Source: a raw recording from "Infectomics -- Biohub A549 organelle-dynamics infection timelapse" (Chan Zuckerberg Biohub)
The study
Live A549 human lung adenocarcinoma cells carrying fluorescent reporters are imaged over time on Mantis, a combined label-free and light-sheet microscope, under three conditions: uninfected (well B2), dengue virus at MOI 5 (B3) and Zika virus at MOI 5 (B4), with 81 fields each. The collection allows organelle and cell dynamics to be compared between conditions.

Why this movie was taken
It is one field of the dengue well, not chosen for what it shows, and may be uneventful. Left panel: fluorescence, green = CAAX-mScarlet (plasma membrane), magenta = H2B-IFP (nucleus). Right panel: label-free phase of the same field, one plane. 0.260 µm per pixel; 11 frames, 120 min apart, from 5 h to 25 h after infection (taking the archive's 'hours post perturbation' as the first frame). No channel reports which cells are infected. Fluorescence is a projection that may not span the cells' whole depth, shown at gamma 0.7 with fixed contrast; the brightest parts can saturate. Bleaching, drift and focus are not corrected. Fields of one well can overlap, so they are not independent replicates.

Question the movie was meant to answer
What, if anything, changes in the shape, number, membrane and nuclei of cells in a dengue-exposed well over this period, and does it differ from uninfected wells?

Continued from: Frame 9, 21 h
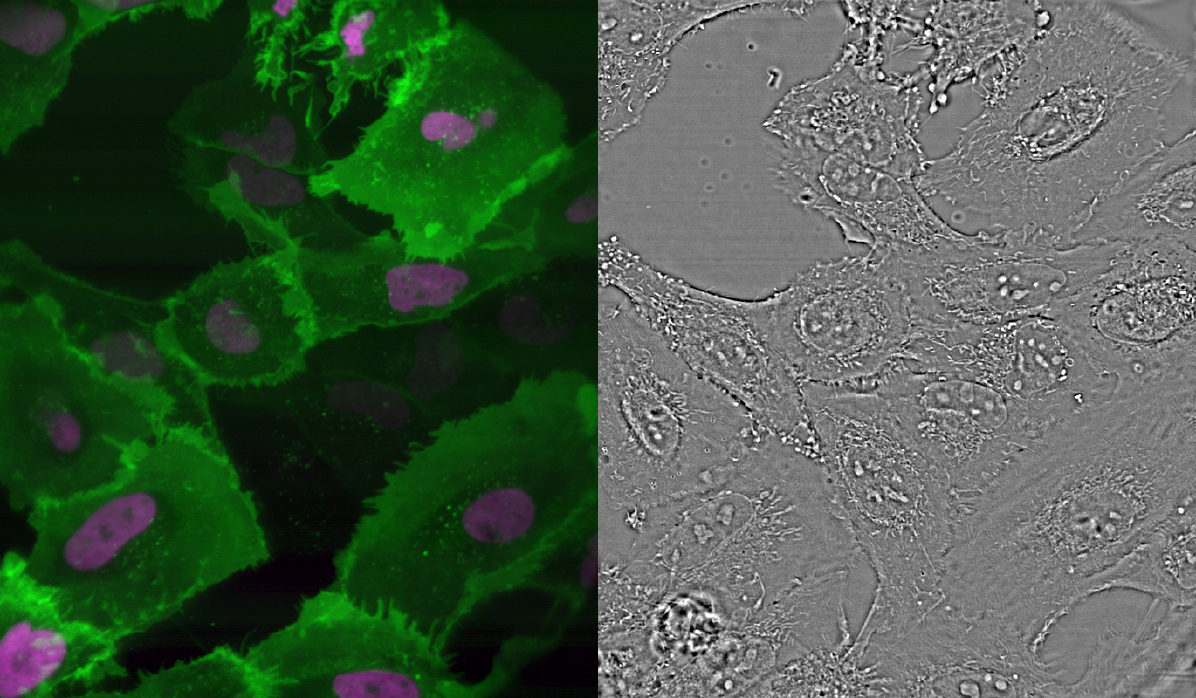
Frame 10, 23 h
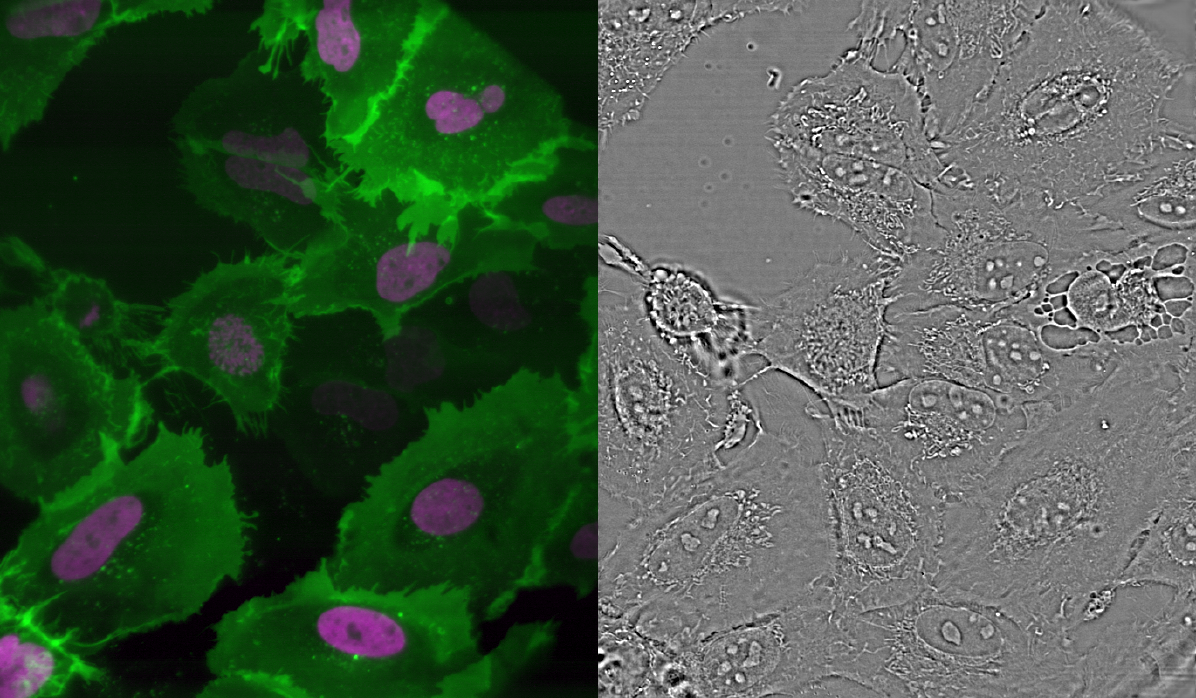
Two neighbouring A549 cells at left are entering division, the first clear mitotic figures here. The dim cell has rounded up, and its H2B, an oval nucleus at 21 h, is now a narrow bar, probably a metaphase plate seen edge-on. CAAX-rich retraction fibres still tie it to neighbours and would guide respreading. The next cell's H2B has become coarse and thread-like and its nucleoli have faded in phase, as in prophase, though it remains flat.

The top cell now has a smooth nucleus and spread membrane against the lobed-nucleus cell, favouring completed division over apoptosis; the second daughter is probably out of view.

At right, a barely labelled cell has drawn its granular cytoplasm in around its nucleus and is ringed by large, clear blisters in phase, while its dim H2B remains smooth and uncondensed. This may be lytic injury, with membrane blisters or swollen vacuoles, but reversible blebbing is possible; CAAX, weak in this cell, does not outline the blisters. A cell in another dengue field shows the same ring at this hour, and none was found in three uninfected fields. Dengue could contribute, yet two cells of unknown infection status cannot show it. Meanwhile, continued mitosis shows no field-wide cell-cycle arrest.

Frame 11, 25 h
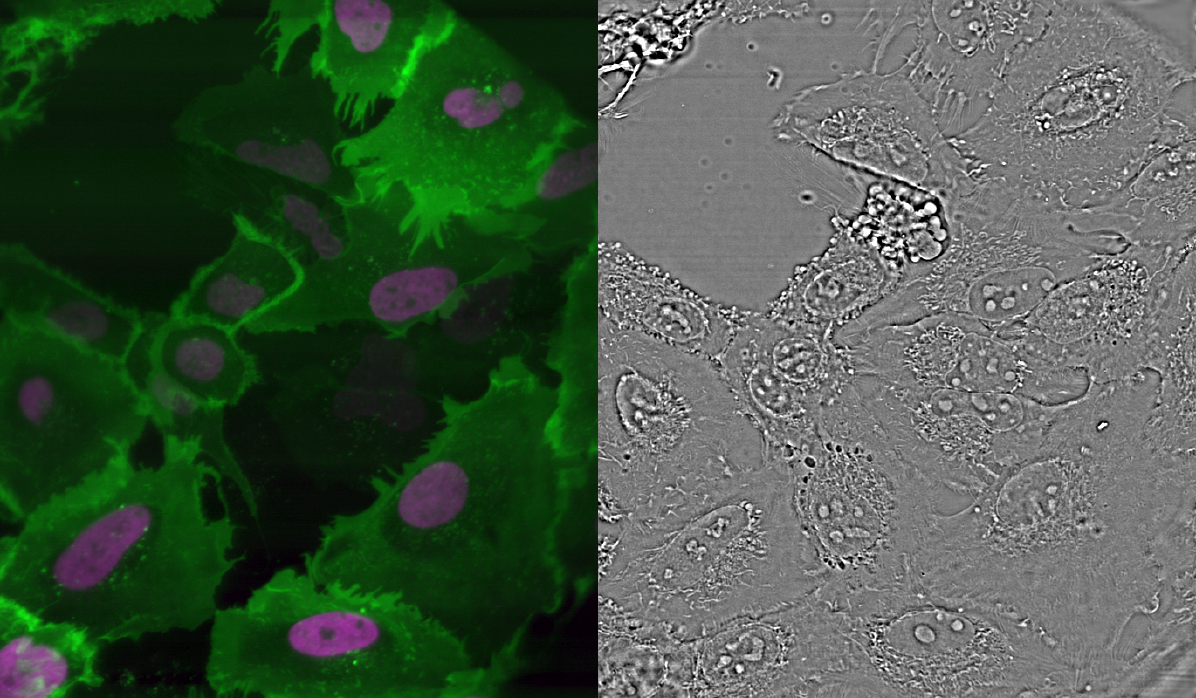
Both dividing cells at left have probably completed mitosis. Four interphase-like nuclei replace the metaphase and prophase figures, with nucleoli visible again in phase. Matching H2B levels suggest the dimmer outer pair came from the metaphase cell and the brighter inner pair from the prophase cell. The daughters are smaller, with CAAX-rich borders, and are respreading against neighbours.

The blistered cell at right is probably the now flatter, granular cell with dim H2B and no blisters. That makes the lytic injury suggested at 23 h less likely than reversible blebbing or vacuolation.

One of the paired dim cells has collapsed into a cluster of refractile blebs over an irregular, beaded nucleus, with fibres still marking its former spread. Apoptosis is possible, but its H2B is no brighter than its sister's, so strong chromatin condensation is not evident, and mitotic blebbing remains an alternative. The upper-left cell has also contracted into a refractile mass, leaving CAAX-rich strands, with its nucleus no longer visible. Two other dengue fields also contain collapsed, blebbed bodies at this hour, and three uninfected fields contain none. That suggests a late effect in this well, but infection status is unknown and each condition is a single well, so neither contraction can be assigned to dengue.

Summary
A549 cells crawl by pushing out lamellae and releasing old adhesions. Here that motility, with divisions, turns a sparse group into a more continuous but still gapped layer. From 5 to 9 h, the cells spread, form bridges and break them. From 11 to 19 h, a strongly labelled cell crosses the group at about 15–22 µm per hour, leaving CAAX-rich retraction fibres while neighbours fill its space; it has probably left view by 21 h.

Division runs through the movie. A nearly unlabelled pair is probably finishing division at 5 h. Dim cells have probably divided by 17 h and by 19 h, each leaving smaller nuclei with roughly half the H2B, and a top-edge cell is probably dividing at 21 h. At 23 h, two neighbours at left show probable metaphase and prophase figures; four interphase-like nuclei follow at 25 h. Most interphase nuclei keep smooth chromatin and nucleoli while changing shape, probably under cytoskeletal force.

Loss, contraction and blistering appear late. One labelled cell vanishes between 17 and 19 h, by detachment, death or leaving view. One cell blistered at 23 h probably flattens by 25 h, when a different cell is strongly blebbed and an upper-left cell has collapsed. Dengue replication itself is invisible to these markers.

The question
The movie answers this partly. Within this dengue-exposed field, cells become more connected (compare 5 and 15 h), and visible labelled nuclei rise modestly, from about 14 to 18, through both entry and division. CAAX follows ruffles, tails and contacts without a uniform change. Nuclei deform and H2B dims, but there is no widespread condensation or fragmentation.

Three uninfected fields also show crawling, gap closure, mitosis and H2B dimming, so those are not dengue effects. What differs is late: collapsed, blebbed cells are present at 25 h in this and two other dengue fields and absent from the uninfected ones, where phase roughness stays low (under 1% of the area, against 3–10%). A ring of blisters at 23 h appears in two of the three dengue fields and no uninfected one. This fits early virus-induced death; A549 cells infected at the same multiplicity reached about 16% death by 48 h in one study (PMC3817122). It remains suggestive, because there is one well per condition, density varies between fields and nothing marks infected cells. Most cells here remain spread at 25 h.

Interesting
1. The lobed nucleus at upper right repeatedly opens and regroups, becoming compact by 21 h, with a side lobe tied on by a thin H2B thread. A separate bright body about 3 µm across, probably a micronucleus, fades at 13 h and is not seen again; the body visible from 21 h is the side lobe. I am confident of the reshaping, less so of whether the micronucleus was lost or only left the imaged depth. Three-dimensional imaging with lamin and centromere staining would test this.

2. The migrating cell leaves branched CAAX-rich fibres and puncta (17–19 h). Retraction fibres are likely; migrasomes, vesicles that form at the ends and branch points of such fibres (PMC10397319), are only a guess. Faster imaging with tetraspanin-4 would test for them, and dengue antigen staining could ask whether they carry virus.

3. One of two probable sisters blebs strongly at 25 h while the other stays spread. Apoptosis is possible but uncertain, because condensation is not clear; mitotic blebbing is an alternative. Imaging every few minutes with a caspase-3/7 reporter, then staining dengue NS3 or double-stranded RNA, would separate these and show whether infection differs between sisters.

